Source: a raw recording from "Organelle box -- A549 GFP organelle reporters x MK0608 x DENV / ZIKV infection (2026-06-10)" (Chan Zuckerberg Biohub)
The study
Live A549 human lung adenocarcinoma cells carry one GFP organelle marker and one mCherry virus reporter per well. Wells are uninfected or infected with dengue or Zika virus, and receive MK-0608, a chemical inhibitor of viral genome replication, or its solvent DMSO.

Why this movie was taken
It is one of many fields in the collection, made to compare organelles and the virus reporter across infection and drug conditions; nobody chose it for what it shows. This field is dengue-infected with DMSO (well C2). Top left: GFP-TOMM20 (mitochondrial outer membrane), a maximum projection that may not span the cells' whole depth. Top right: label-free phase, one plane. Bottom left: mCherry pAL40, a dengue infection sensor; from general knowledge, such sensors are anchored in the endoplasmic reticulum and move into the nucleus once the viral protease cuts them. Bottom right: merge, GFP green, mCherry magenta. Four frames at 0, 6, 12 and 18 h after the first; filming began a few hours after virus was added, dose not given. 0.352 µm per pixel. Contrast is fixed, gamma 0.7, and bright parts can saturate. No bleaching, drift or focus correction; cells can move, divide or detach unseen between frames.

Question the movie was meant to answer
Do the sensor's distribution and brightness, the mitochondria and the cells' appearance change over 18 h in dengue-infected, vehicle-treated cells, and if so how and in which cells?

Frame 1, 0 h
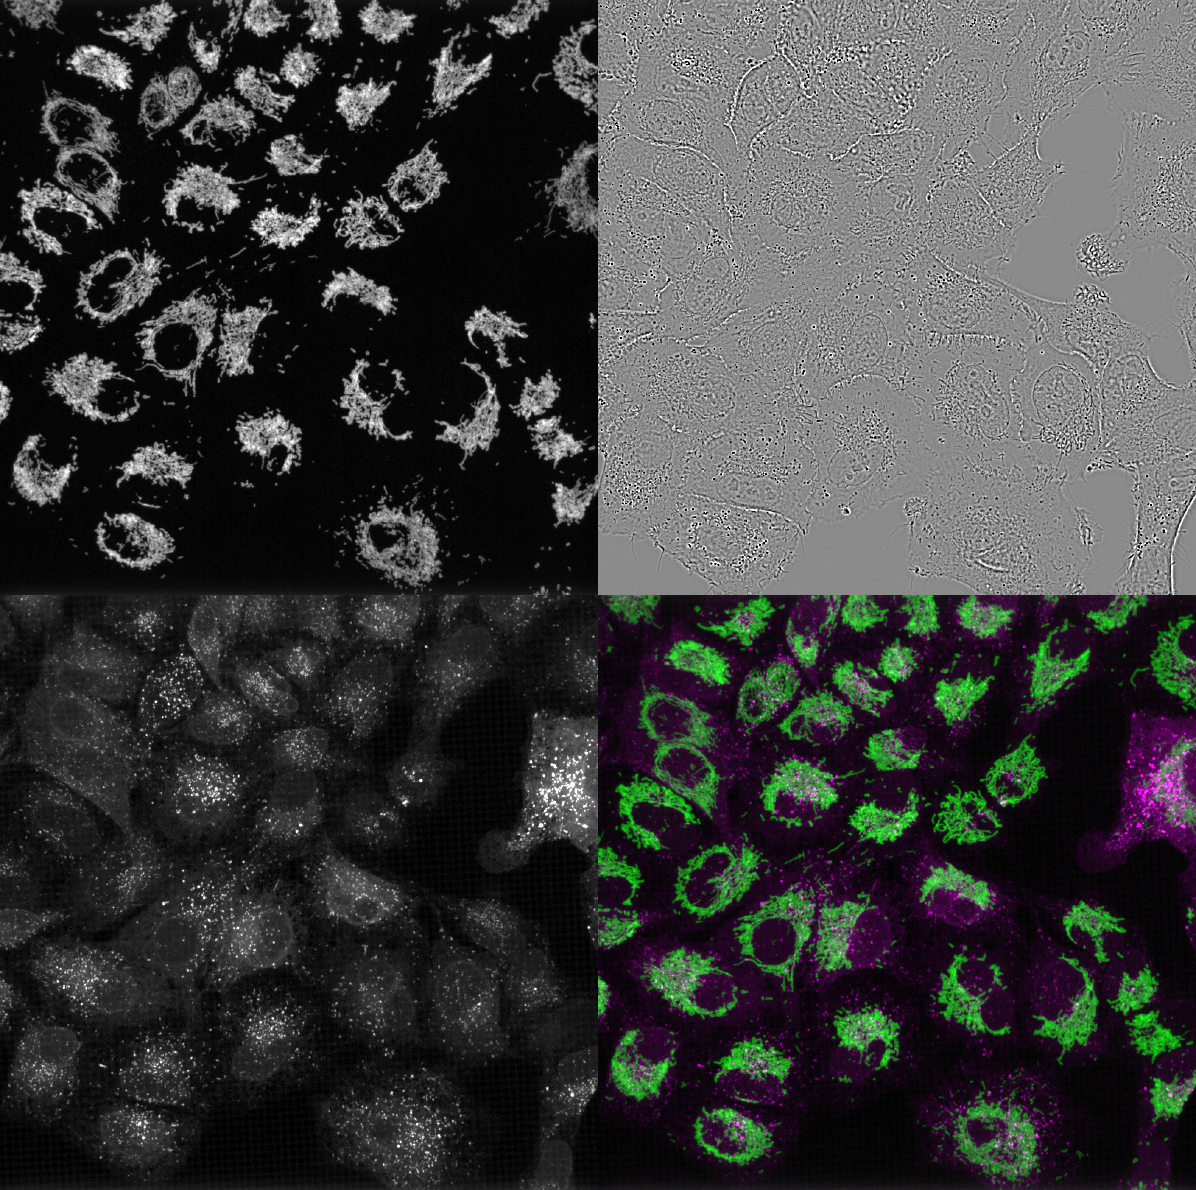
These A549 lung epithelial cells form a nearly confluent, spread sheet, and the experiment asks how dengue remodels them as it replicates. Dengue RNA is translated at the endoplasmic reticulum into a polyprotein, which the viral NS2B-NS3 protease helps cut, and replication then proceeds on remodelled ER membrane. The pAL40 sensor should report that protease: intact it stays on the ER, and once cut its mCherry moves into the nucleus. DMSO leaves replication unblocked. TOMM20 follows mitochondria, whose fusion and fission dengue is known from other work to alter, in directions that differ between studies.

At this point the cells look healthy: they lie flat and attached, and their mitochondria are mostly threadlike networks wrapped around or capped to one side of the nucleus. The sensor is mostly a weak cytoplasmic haze plus perinuclear puncta, probably mCherry accumulating in lysosomes, where it resists acid and proteases. A few nuclei are slightly brighter than their surroundings, but none shows the strong filling expected of extensive cleavage. The far brighter cell at the gap's edge has intense cytoplasmic puncta, which more likely reflects high sensor expression than infection. Most cells are therefore uninfected or too early for clear protease activity; this frame cannot separate the two.

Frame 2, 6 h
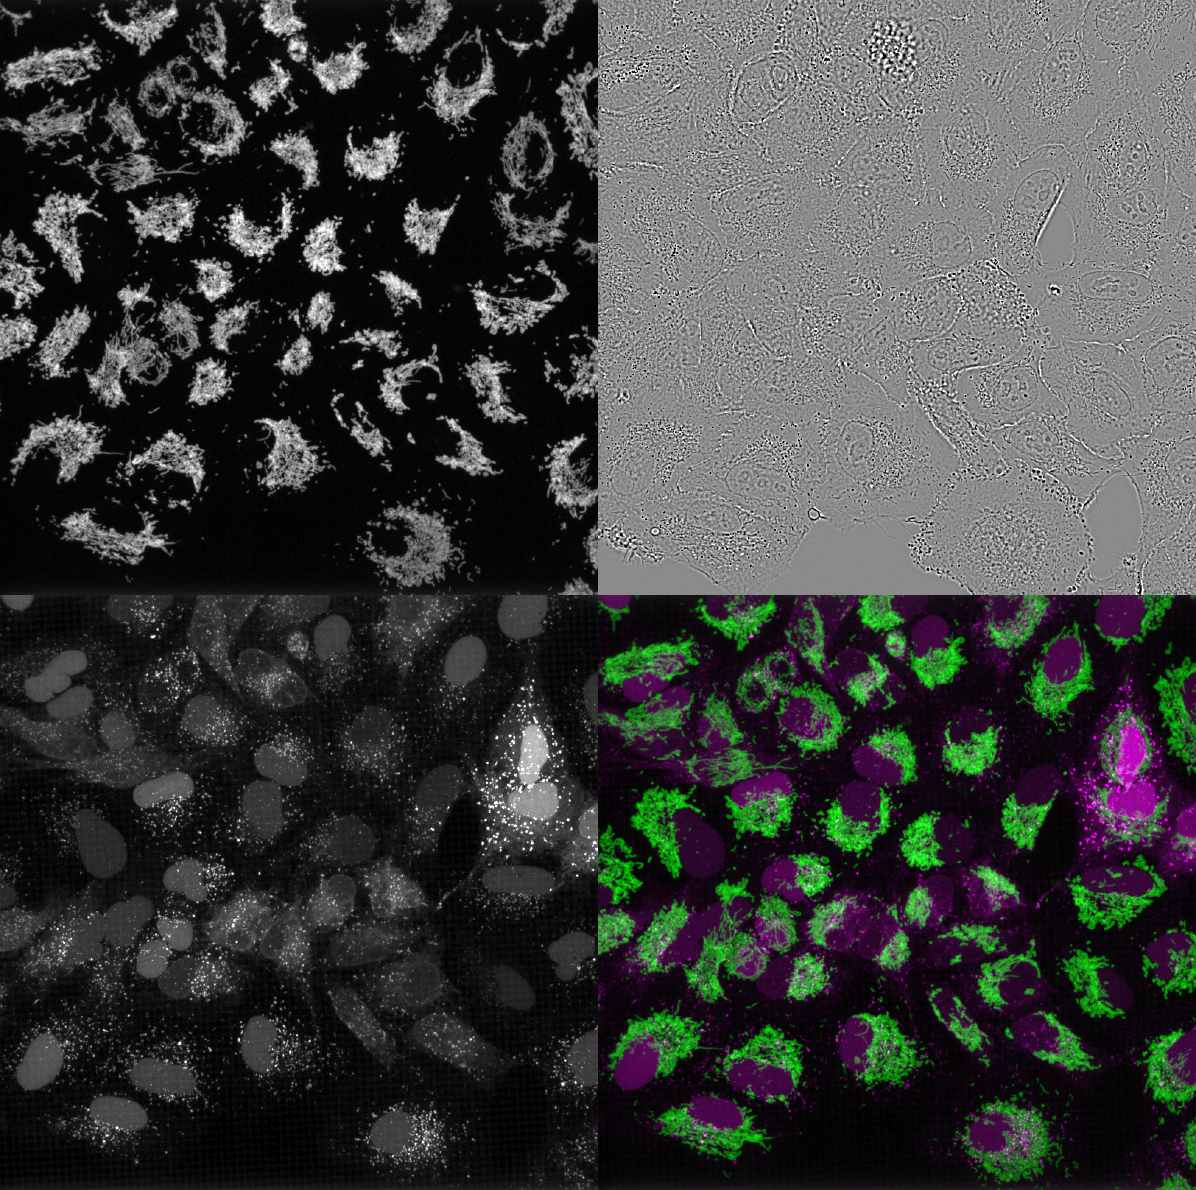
Viral protease has probably become active in most of these cells: sensor mCherry now fills roughly two thirds of nuclei evenly while the cytoplasmic haze around them has thinned, as expected if NS2B-NS3 cuts it from the ER and frees it for nuclear import. Uninfected, DMSO-treated cells in this collection show no such filling at this time, so the change follows from infection. A similar ER-anchored dengue sensor begins to enter nuclei about 8 h after infection [PMC9640912]. So most cells here were probably infected but too early at the last frame, and so many converting within 6 h suggests a fairly synchronous first round. Some cells, notably in the crowded centre and upper left, still hold cytoplasmic haze with little nuclear excess, so they are probably later or uninfected.

The very bright region now has two intensely filled nuclei, so high expression and cleavage probably coincide there; brightness alone does not rank infection. Several filled nuclei are already notched or lobed, but so is at least one unconverted nucleus, and uninfected A549 cells have lobed nuclei too, so filling partly just makes nuclear shape visible. Perinuclear puncta persist, consistent with lysosomal mCherry that cleavage cannot release. Mitochondria remain threadlike, without general fragmentation, and cells have spread into much of the gap. One granular, blebbed body with condensed sensor near the top is probably a dying cell, but protease activity otherwise precedes obvious damage.

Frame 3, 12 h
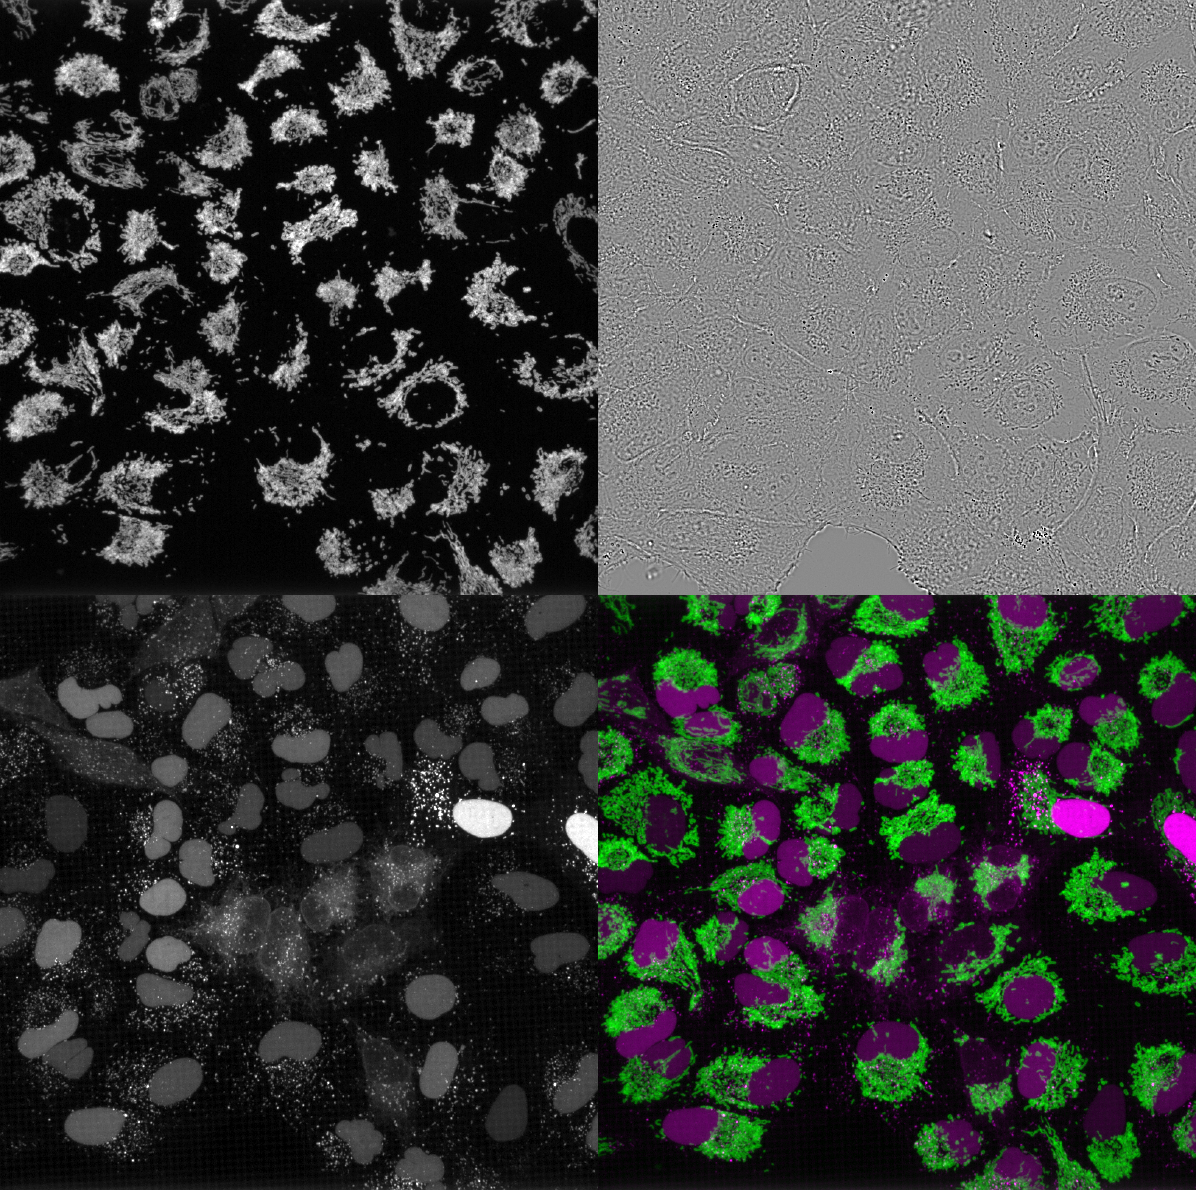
Viral protease activity is now evident in roughly five of every six cells. Cut sensor fills most nuclei evenly, and the cytoplasm around them is almost dark apart from puncta, so cleavage probably outpaces the supply of new intact sensor. A cluster in the crowded centre keeps ER-like haze with outlined nuclei that are no brighter than the cytoplasm; these cells are uninfected, late or resistant. Long cells at the upper left and one near the lower gap hold a more even haze, with nuclei about as bright as their surroundings, so limited cleavage is not excluded there. The very bright cells have shifted most of their sensor into saturated nuclei, supporting high expression plus cleavage.

Many converted nuclei are kidney-shaped or lobed, with mitochondria often nestled against the notch, and one nucleus that was lobed at 6 h is now more deeply cut. In other flavivirus work, replication membranes converge beside the nucleus [PMC10754076], where they could press on it. That remains a guess: some unconverted cells in the central cluster have divided or lobed nuclei too, and uninfected A549 cells show them, so crowding or older mitotic errors could contribute. Mitochondria look more compact in some cells but remain networked in many, and uninfected wells look similar at this time, so no infection-linked fragmentation is evident. The sheet has nearly closed the gap without widespread rounding or detachment, so infection is not yet visibly killing cells.

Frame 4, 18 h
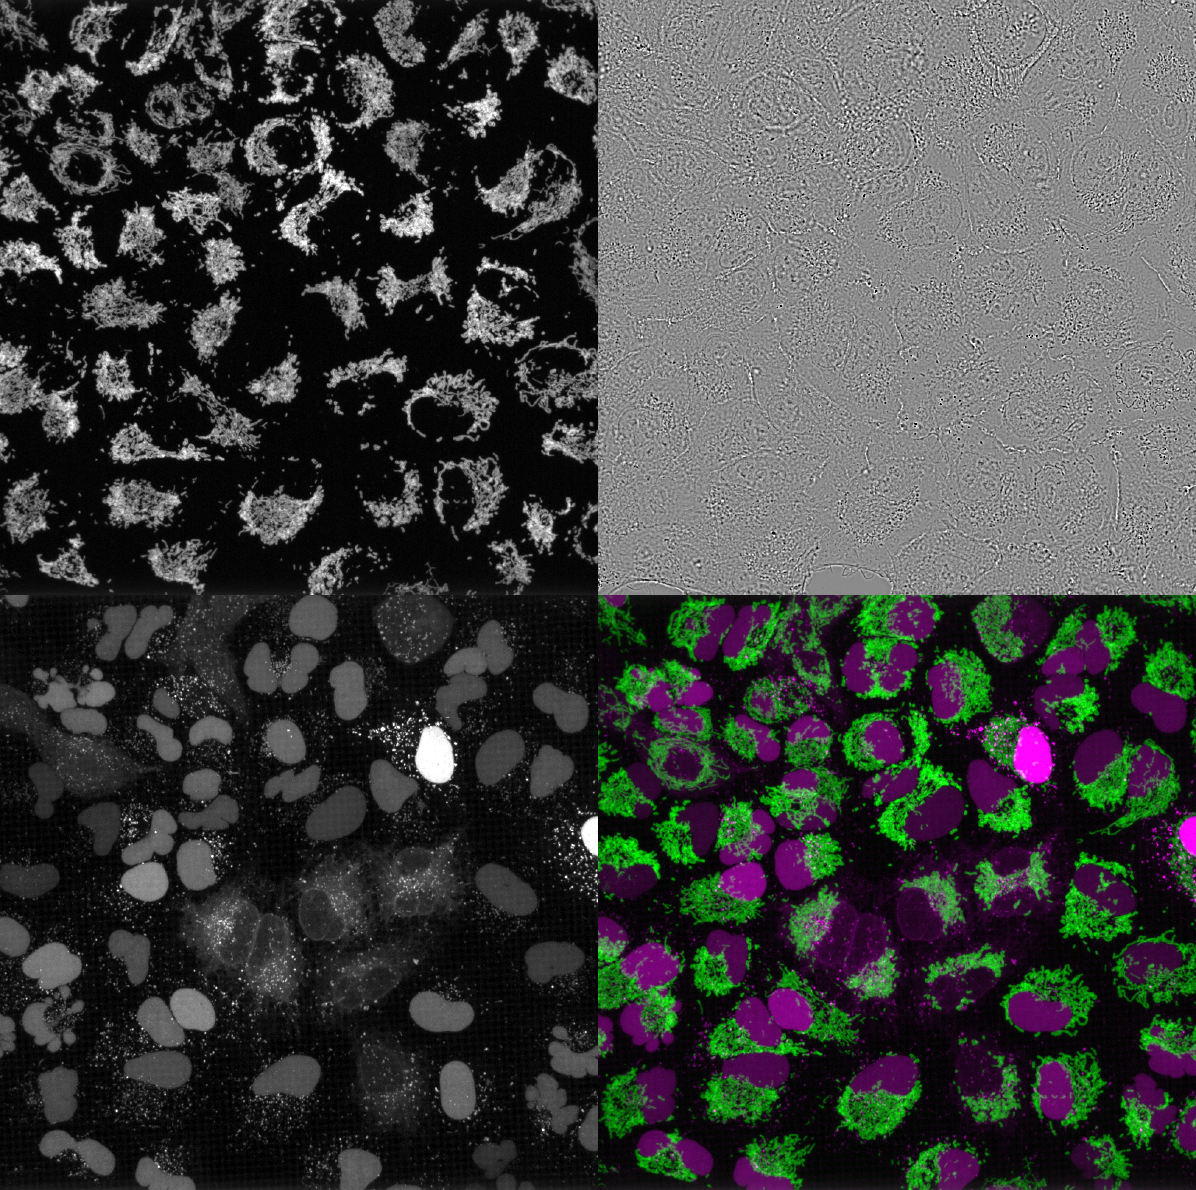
Infected cells hold the cleaved state, with little visible conversion of further neighbours: most nuclei stay filled with sensor, and many are slightly brighter than at 12 h, as if cut mCherry is still being added. The central cluster, upper-left cells and one near the lower gap still hold sensor in their cytoplasm. Haze in the central cluster is about as strong as before and outlines some nuclei, as intact ER sensor would. Persisting since 6 h beside converted cells makes mere lateness less likely; these cells may be uninfected, resistant or low in protease.

A few converted cells now have nuclei split into many small lobes; one of them was three-lobed at 6 h and has fragmented step by step. Their mitochondria persist and the sheet remains attached, which argues against apoptosis. Membrane indentation alone seems an incomplete explanation, and failed mitosis between frames is another. Simpler lobing is also present in unconverted central cells, so lobing as such does not report protease. One large rounded cell near the top, ringed by retraction fibres, has short mitochondria and sensor spread through the whole cell with no nuclear boundary. It is probably in mitosis, its nuclear mCherry released as the envelope broke down.

Mitochondria are compact in many cells, while an unconverted upper-left cell keeps long, aligned threads. Central unconverted cells also have compact mitochondria, and uninfected wells lose thread alignment to a similar degree by this time, so crowding is as good an explanation as dengue. Protease activity therefore clearly precedes any widespread cell death.

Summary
Dengue translates its polyprotein at the ER, where its protease can cut the anchored pAL40 sensor and free mCherry to enter the nucleus. At 0 h, these A549 cells formed a spread sheet with threadlike mitochondria, and the sensor lay mostly in weak cytoplasmic haze and perinuclear, probably lysosomal, puncta. By 6 h, roughly two thirds of nuclei had filled, so protease had probably become active in much of the sheet. By 12 h, about five in six cells had converted and their cytoplasm had cleared, as expected if cleavage outpaced the supply of intact sensor. At 18 h the pattern held: a central cluster and a few other cells kept cytoplasmic sensor. Some nuclei were lobed from 6 h on, and a few were split into many small lobes by 18 h. Cells largely closed the gap and the sheet stayed attached. A blebbed, granular body at 6 h was probably a dying cell, and a rounded cell at 18 h was probably dividing, but there was no visible wave of death.

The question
The sensor's redistribution is answered clearly: cytoplasmic at 0 h, nuclear in most cells at 6 h and in more at 12 and 18 h. Converted nuclei brightened as their cytoplasm dimmed, while the holdouts kept haze. Two uninfected fields, one with DMSO and one with MK-0608, showed no conversion over 18 h. A dengue-infected MK-0608 field still looked unconverted at 6 h, then converted partly by 12 h and mostly by 18 h. The redistribution therefore depends on infection, and the drug probably delays it, though one field per condition cannot size the delay. Cells differ greatly in brightness, in uninfected wells too, which probably reflects expression, so it does not measure viral load. Mitochondria became somewhat more compact and less aligned, but to a similar degree without virus, so no dengue effect on them is shown. Appearance changed mainly in nuclear shape, and 6 h gaps hide individual cell histories.

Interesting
Some converted nuclei are deeply lobed and still retain mCherry, suggesting each lobe has a sealed envelope; one went from three lobes at 6 h to many by 18 h. Lobed nuclei also occur in unconverted and uninfected cells, so filling with mCherry partly reveals shapes already there. Perinuclear viral membranes, lamina damage or failed mitosis could drive the extreme cases; whether dengue adds to them is open. Imaging DNA and lamin every few minutes, with uninfected controls, would separate these.

The unconverted central cells form a contiguous group from 6 to 18 h. They could share ancestry, poor viral entry or local interferon protection; I am fairly sure of the persistence but not of its cause. Staining for viral RNA and envelope protein would separate uninfected cells from infected ones with low protease, and blocking JAK signalling would test interferon.

Perinuclear puncta became about 30% fewer between 6 and 18 h. Cleavage might divert sensor from ER turnover in lysosomes, but an uninfected MK-0608 field lost a similar share while an uninfected DMSO field hardly did, so bleaching, focus or crowding could explain it. Lysosome labelling and a cleavage-resistant sensor would test this.

